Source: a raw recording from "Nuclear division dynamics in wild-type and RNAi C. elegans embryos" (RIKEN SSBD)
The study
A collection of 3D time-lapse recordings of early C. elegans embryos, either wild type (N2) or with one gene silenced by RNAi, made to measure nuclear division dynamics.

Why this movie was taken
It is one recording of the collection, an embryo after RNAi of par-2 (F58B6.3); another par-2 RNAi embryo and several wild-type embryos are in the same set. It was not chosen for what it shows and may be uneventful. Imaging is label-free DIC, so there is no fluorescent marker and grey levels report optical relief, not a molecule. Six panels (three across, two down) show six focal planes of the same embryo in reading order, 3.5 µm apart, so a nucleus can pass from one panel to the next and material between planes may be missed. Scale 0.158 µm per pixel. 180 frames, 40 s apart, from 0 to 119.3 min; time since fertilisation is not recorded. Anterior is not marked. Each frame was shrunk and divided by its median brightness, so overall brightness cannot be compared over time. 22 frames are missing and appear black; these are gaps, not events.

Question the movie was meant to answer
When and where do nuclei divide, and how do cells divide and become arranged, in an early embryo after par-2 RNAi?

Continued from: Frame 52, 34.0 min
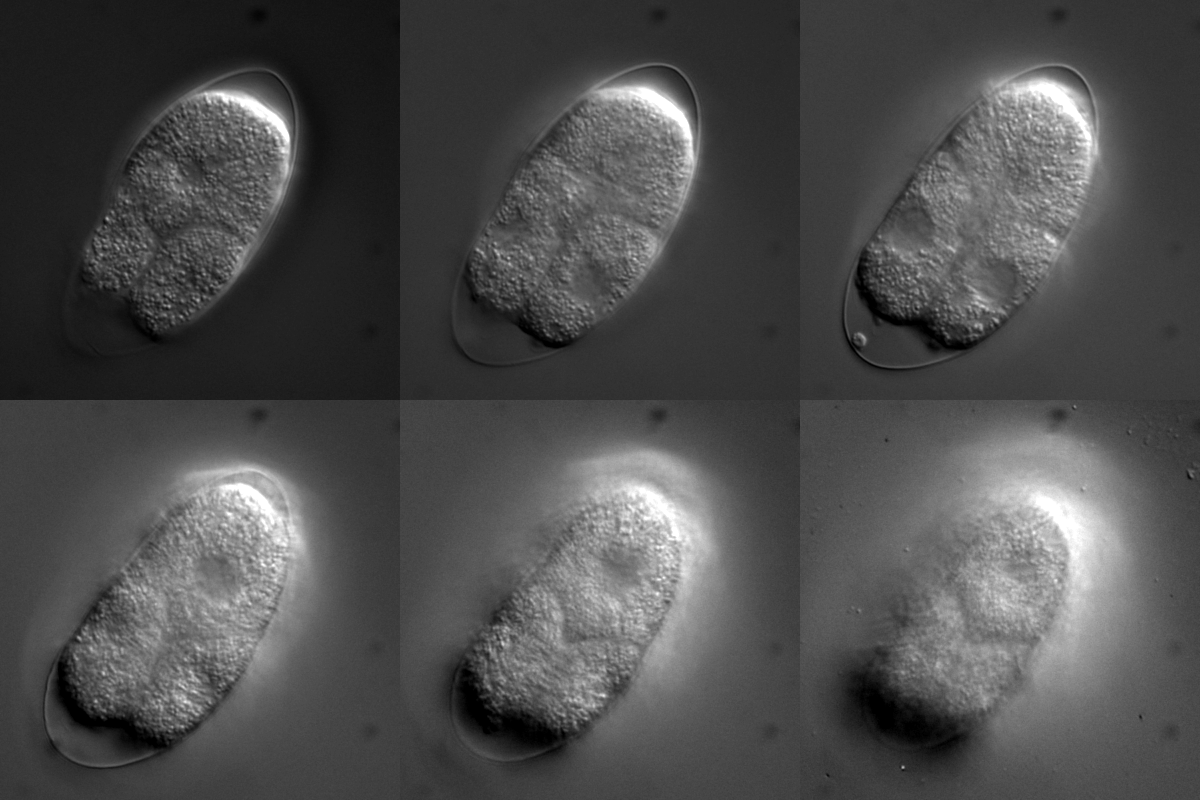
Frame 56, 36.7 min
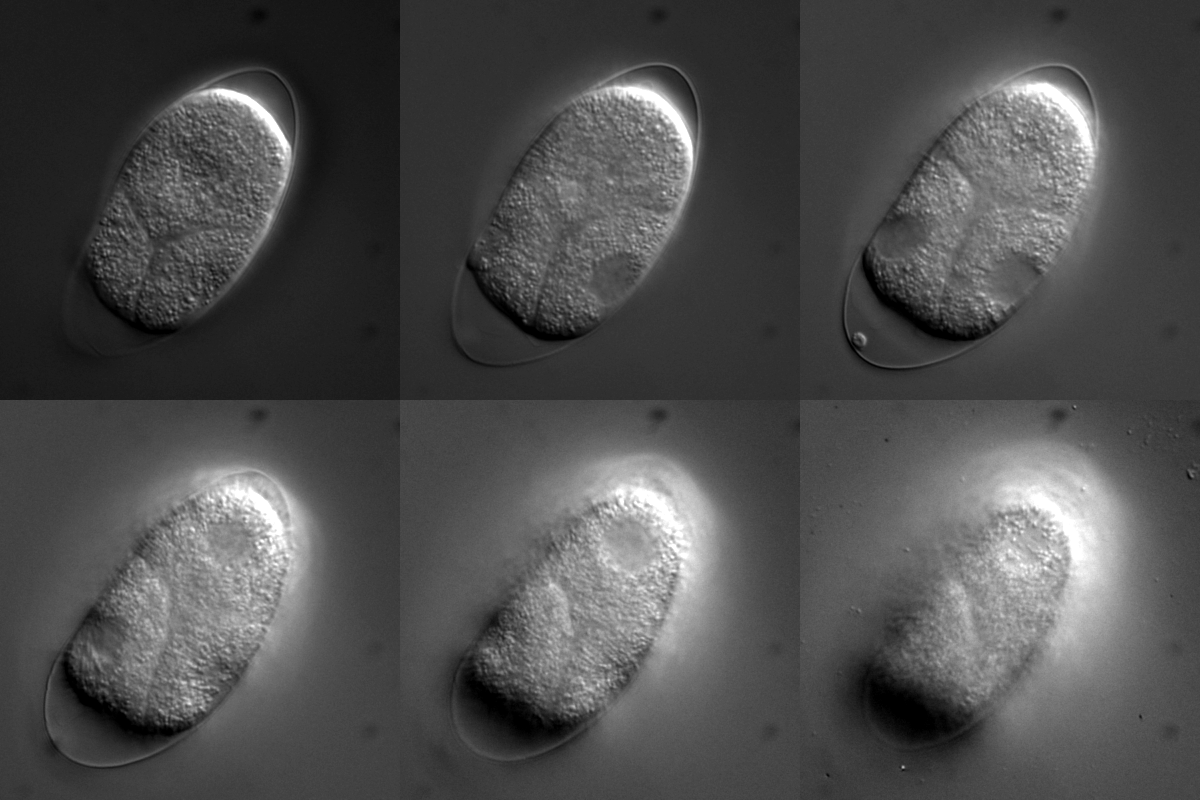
All four cells are probably in interphase and are packing into a compact cluster. Nuclear import and chromatin decondensation probably explain why the nuclei become larger and rounder: the deep putative posterior nucleus reaches about 8-9 µm and shifts toward its pole. The putative anterior sisters' nuclei separate in projection from about 14 to 19 µm, ending near their outer sides. The shallow posterior nucleus remains indistinct.

The putative anterior pair also appears to tilt around the embryo's long axis, with one nucleus becoming clearest nearer the surface and its sister's extending deeper. In the deeper planes, the latter cell pushes a rounded end toward the posterior, while the transverse boundary beside it fades after 34.7 min. The deep posterior cell may therefore be sliding beneath the shallower anterior one. Perpendicular pairs nestling into a more tetrahedral arrangement would explain this.

The anterior notch shallows by 35.3 min and is nearly gone by 36.7 min, consistent with falling cortical tension and adhesion. Spindle orientation, together with shell confinement, is probably setting the contacts.

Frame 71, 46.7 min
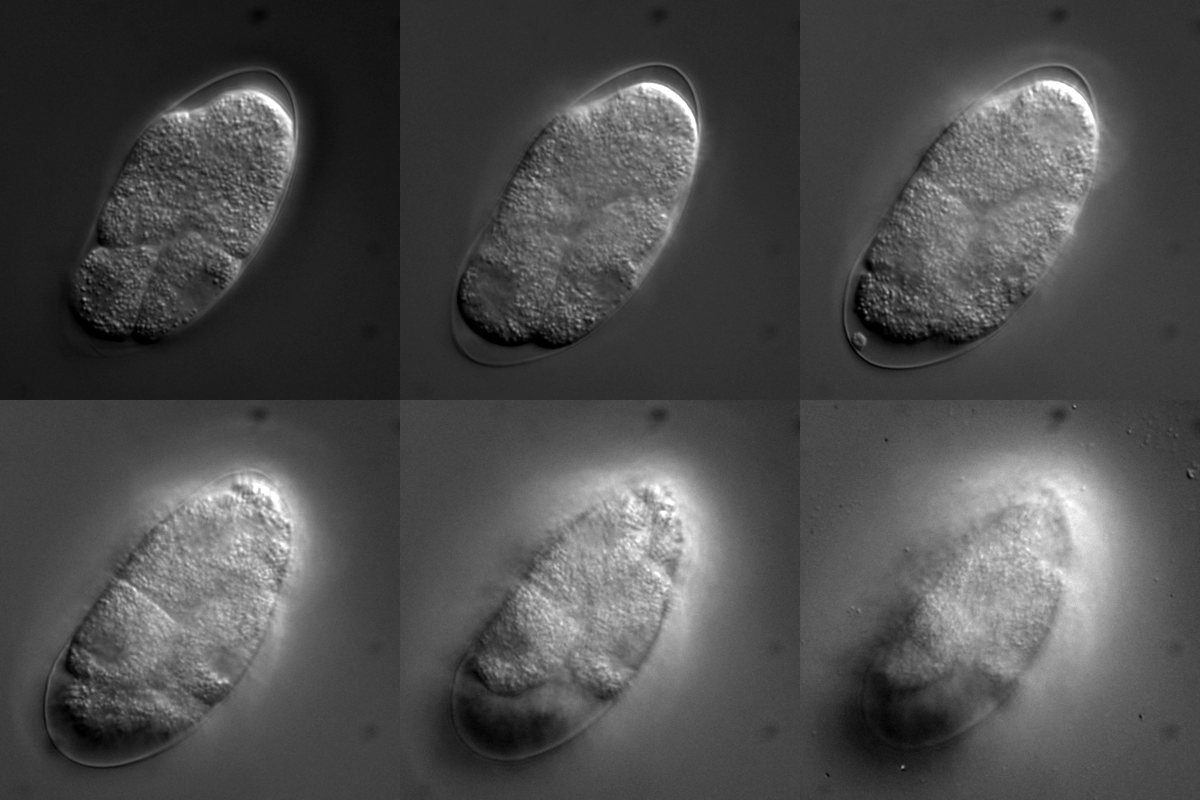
All four cells enter mitosis in one close wave and, by 46.7 min, are furrowing or reforming nuclei. Nuclear import probably swells the clear nuclei until about 40-41 min. Both putative anterior nuclei and the deep posterior one blur between about 42.7 and 44.0 min, as envelope breakdown would produce; the shallow posterior nucleus is too indistinct to time. That is about 16 min after the previous breakdown.

Actomyosin tension probably rounds the cells, sharpening the deep transverse boundary by 45.3 min; its earlier fading may have reflected a flattened, oblique contact, weakening my sliding interpretation. By 46.7 min the anterior sisters each seem to have two smooth, probably reforming nuclei: one near the front in shallow planes, the other at least 7 µm deeper and slightly farther back. Their spindles were therefore probably steeply tilted in depth. The posterior side is notched and its deep tip lobed, consistent with furrows there too, although eight complete cells are not resolved.

Wild-type P2 usually divides several minutes after the AB daughters, so this near-synchrony strengthens the PAR-2-loss reading.

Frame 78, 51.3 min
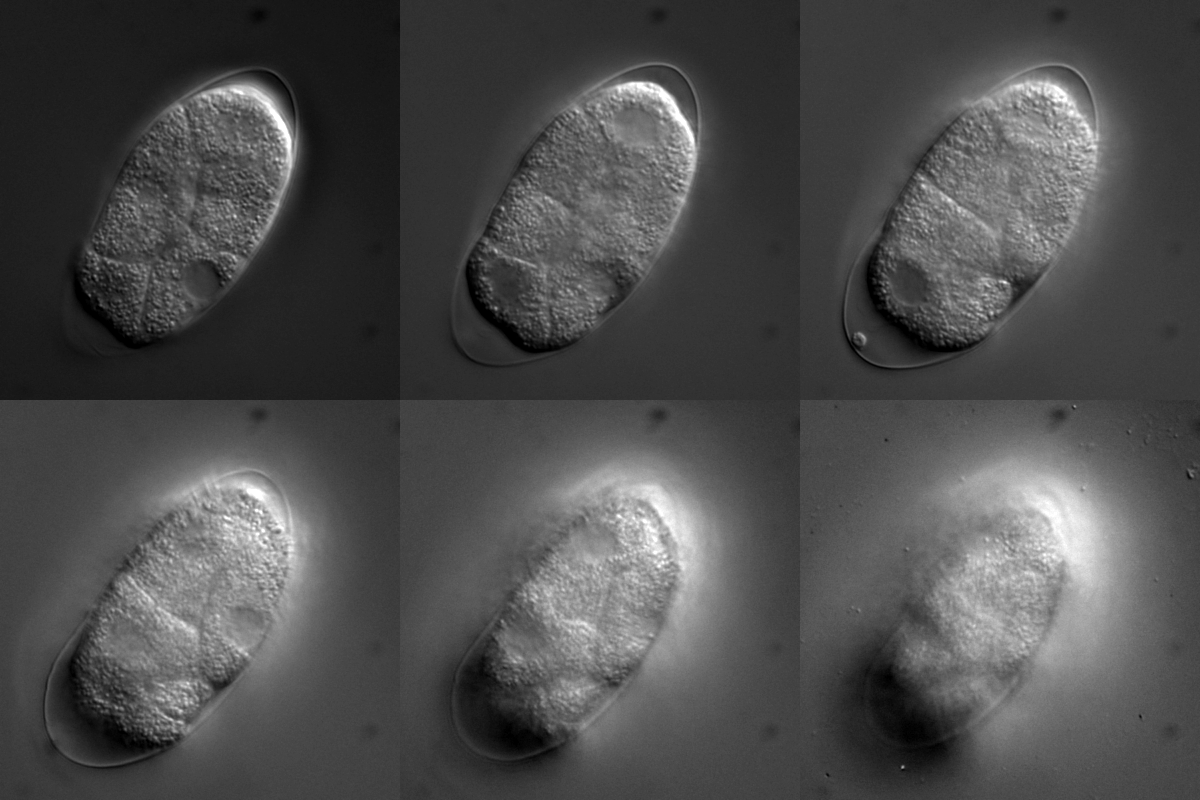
The embryo is completing its third cleavage round and returning to interphase, probably with eight cells. Smooth nuclei are already visible at 46.7 min in the front cells and, deeper, on both flanks. By 48.0 min others are clear at the posterior end, so nuclear reformation there lags by only about a minute or so. Import probably swells them to about 5-6 µm by 51.3 min. I can follow about six nuclei, so eight cells remains an inference.

Actomyosin furrows divide the posterior side too. A shallow notch extends into a lengthwise cleft by 48.0-49.3 min, while a deeper cell is cut crosswise near 48.0 min. Both grooves then flatten into tight contacts, as falling cortical tension and adhesion would produce.

The two front nuclei shift oppositely in depth by about one plane, one becoming shallower and its neighbour deeper, while the posterior nucleus also becomes shallower. The cells are probably repacking around the long axis within the shell. The near-synchrony again fits PAR-2 loss.

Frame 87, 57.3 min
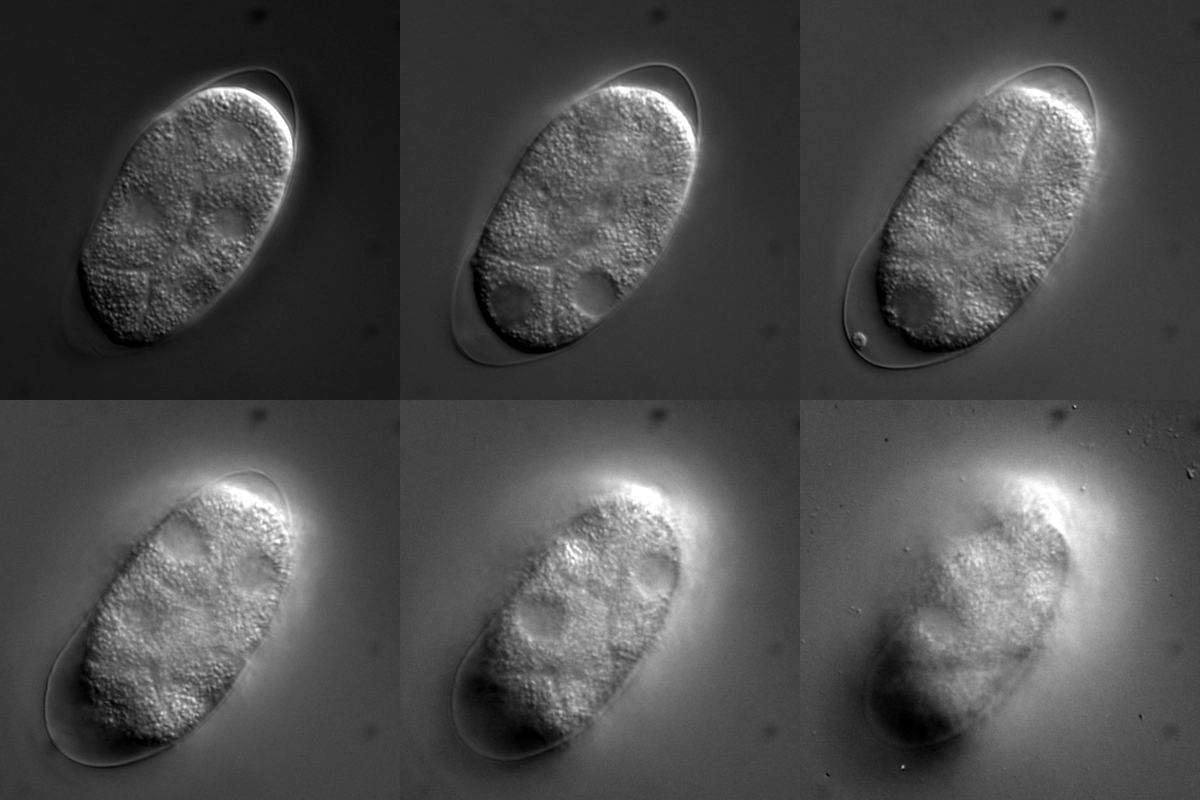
All eight cells are probably still in interphase while they repack, and for the first time I can account for eight nuclei. Two lie at the front, two at different depths toward the posterior, and four on the mid-embryo flanks. This makes last round's inferred eight-cell stage much firmer. Import and chromatin decondensation probably explain why the nuclei become rounder and clearer, reaching about 6-7 µm. None has clearly lost its outline about 14 min after the last breakdown, so the next mitotic wave must test synchrony.

The cells rearrange mostly between 52 and 56 min. The right front nucleus sinks about one plane, and a deep flank nucleus sinks while shifting roughly 8-9 µm toward the posterior. Both posterior nuclei instead become shallower, so this is not simple rotation of the whole embryo. The mid-depth transverse contact fades as a lengthwise one emerges posteriorly. Cortical tension and adhesion are probably exchanging neighbours within the shell, although nuclear centring may contribute.

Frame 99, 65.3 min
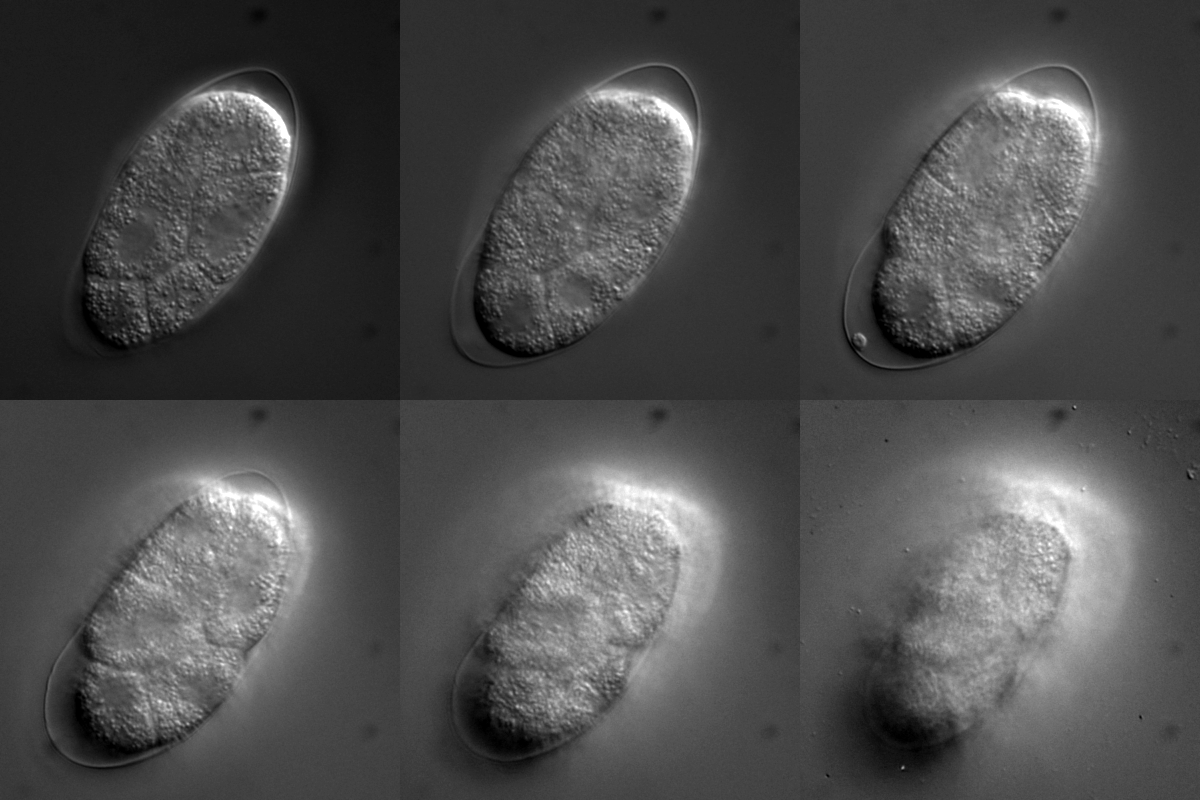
All eight cells are probably entering their fourth mitotic round, although no spindle or new furrow is resolved. The nuclei I can trace remain clear through 62.0 min. They then lose their borders at both ends and on the flanks, mostly between 62.6 and 64.6 min, as expected when envelopes break down and granules invade the nuclear space. One front nucleus and the shallow flank cells keep smooth zones longest, with traces still present at 65.3 min. The spread is therefore only about two minutes, and the putative posterior does not lag. Wild-type posterior lineages usually do, so this still favours PAR-2 loss. The cycle has lengthened to about 20 min from 16, a normal trend as cells shrink.

Rising cortical tension probably rounds the cells, deepening clefts around the front pair and notching the posterior tip, where an existing contact lay. The front nuclei also sink by up to a plane by 62.6 min, so packing was still shifting before mitosis.

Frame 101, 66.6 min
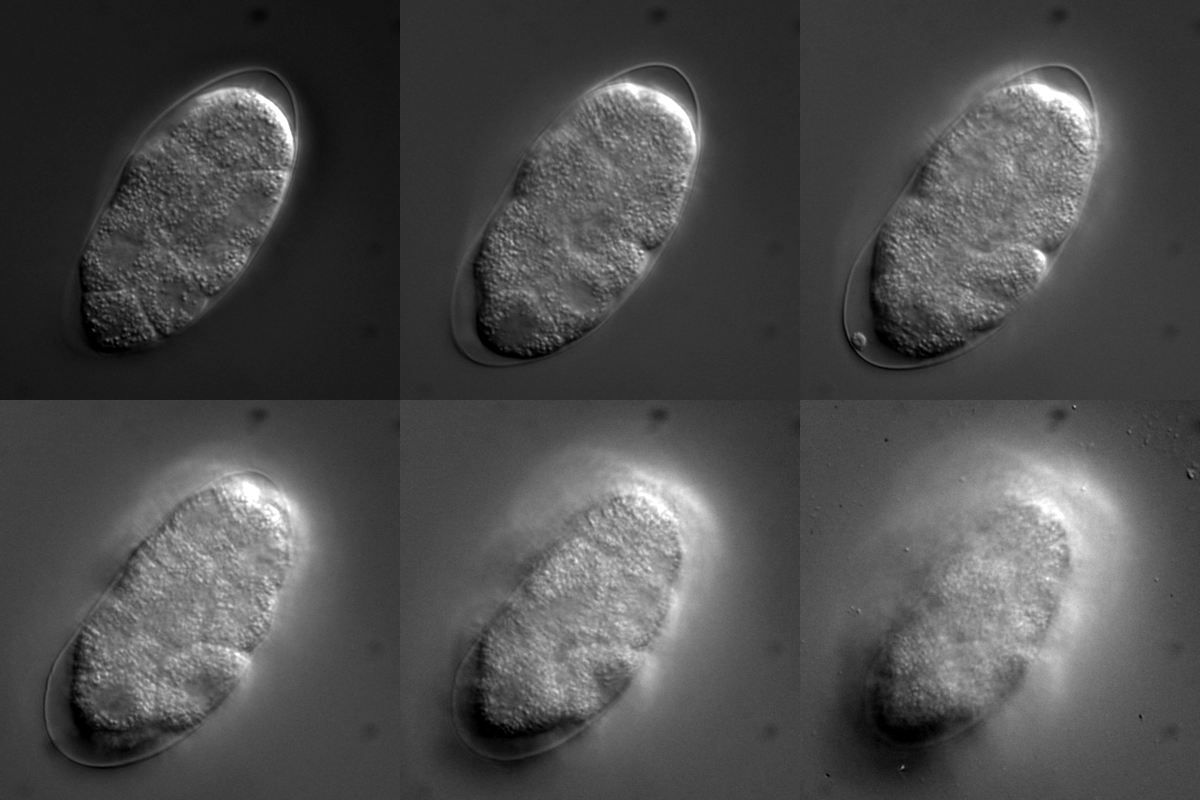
The embryo is well into its fourth mitotic wave, with cell shape now changing faster than any spindle can be followed. Actomyosin tension is probably rounding the cells: at the front pair, a smooth-edged cell bulges toward the mid-embryo, and between 66.0 and 66.6 min a deep flank cleft opens through the second to fourth planes. This could be rounding at an existing contact or a furrow; separated daughter nuclei are needed to decide.

The cells also repack abruptly. The lengthwise boundary between the front pair fades from the middle planes but remains in the shallowest, so one cell probably slides across the other. At the putative posterior, the notch disappears as cells extend into the shell gap, perhaps through anaphase elongation, although whole-embryo rotation is possible.

The shallow flank cells' clear zones shrink and fill with granules, consistent with late envelope breakdown. Clear patches persist in the front pair, but could be nuclear remnants or spindle regions, so they do not establish a lag.

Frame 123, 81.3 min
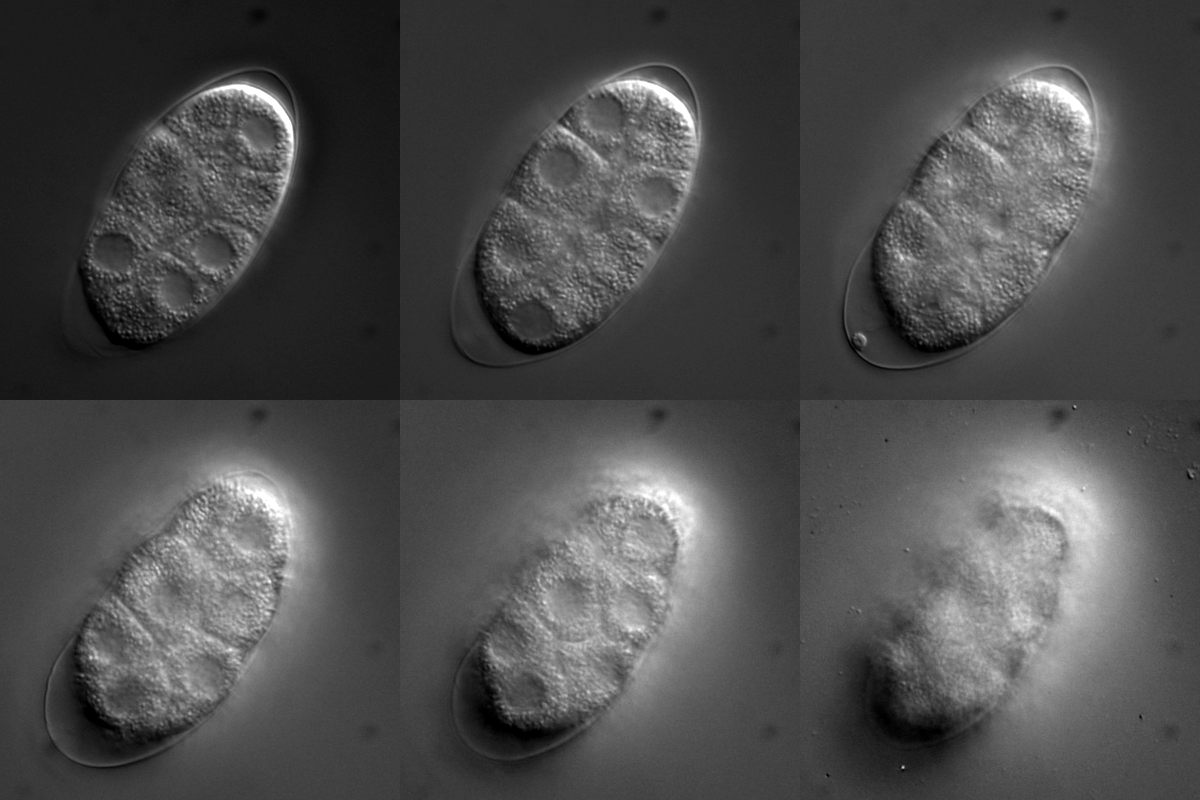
The embryo has completed its fourth mitotic round and settled into a fifth interphase. By 71.3 min, nuclei have reformed at the front, on both flanks and posteriorly. I can now account for about 14 across the planes, roughly eight shallow and six deep, so a 16-cell stage is likely though not fully counted. About half lie toward each end, so both halves have probably completed the round, with no lag visible between them by 71.3 min.

Import and chromatin decondensation probably swell the nuclei, mostly before about 76 min, to roughly 5-6 µm, smaller than in the last cycle, as expected with smaller cells. All those traced keep sharp borders at 81.3 min, about 17-19 min after the last breakdown. This shared interphase is compatible with PAR-2 loss, but the next wave is the test.

Falling cortical tension and adhesion probably flatten the deep flank cleft into a tight contact by 71.3 min. Packing then changes little: nuclei largely hold their places, while one at the front rises by up to a plane in depth.

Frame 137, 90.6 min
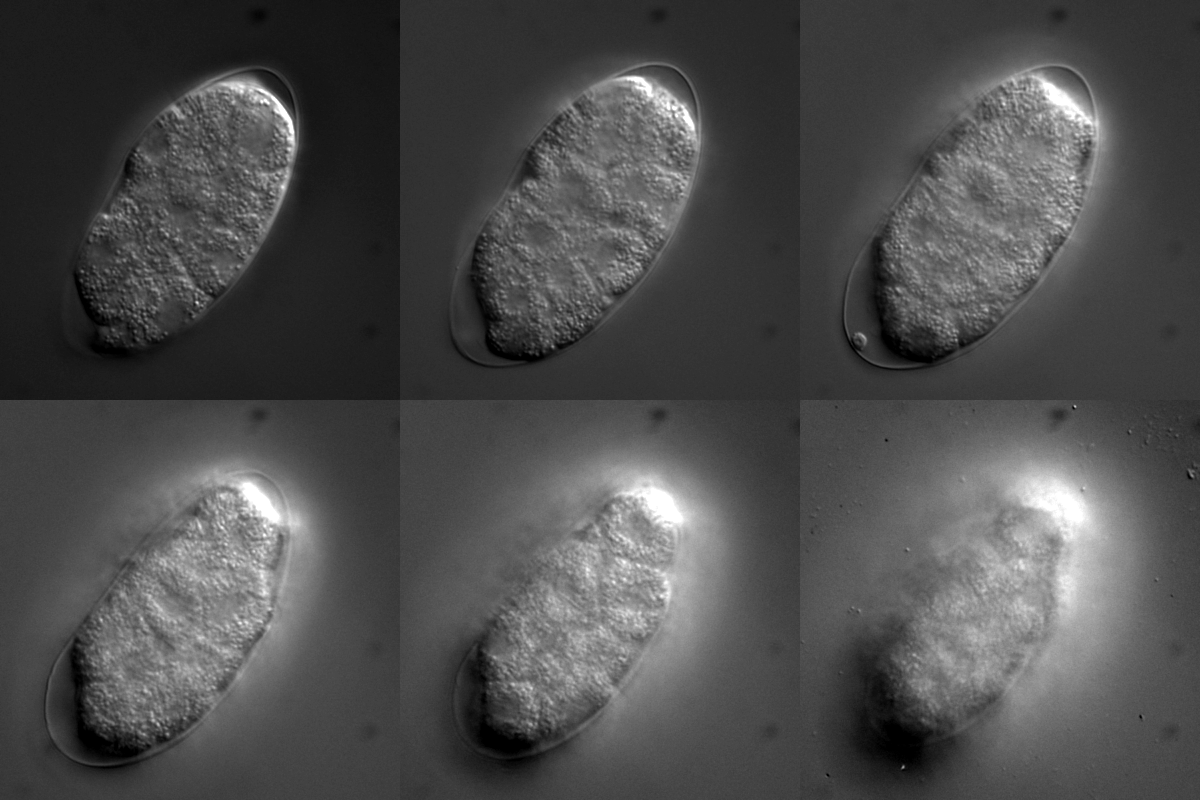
The roughly 16 cells probably enter their fifth mitotic round here, within about three minutes of each other. Nuclei stay mostly sharp through 86.0 min. Shallow nuclei at the putative posterior then lose their borders by 87.3-88.0 min, as envelope breakdown would produce, but shallow and deep nuclei toward the front also begin to blur between 86.6 and 88.0 min. Most are gone by about 89-90 min, with neither end leading consistently. A few smooth zones persist in deeper cells at 90.6 min, though a late zone could be a spindle region. The cycle has lengthened again, to about 25 min from 20. Wild-type lineages are usually more staggered by this stage, so the shared timing still favours PAR-2 loss.

Rising actomyosin tension probably rounds the cells: contacts sharpen by 89.3 min, then the outline changes quickly. By 90.6 min the shallow flank is notched, the posterior tip narrows in the deeper planes and the deep front cells withdraw from the shell. These could be rounding, furrows or repacking; no separated sister nuclei are resolved yet.

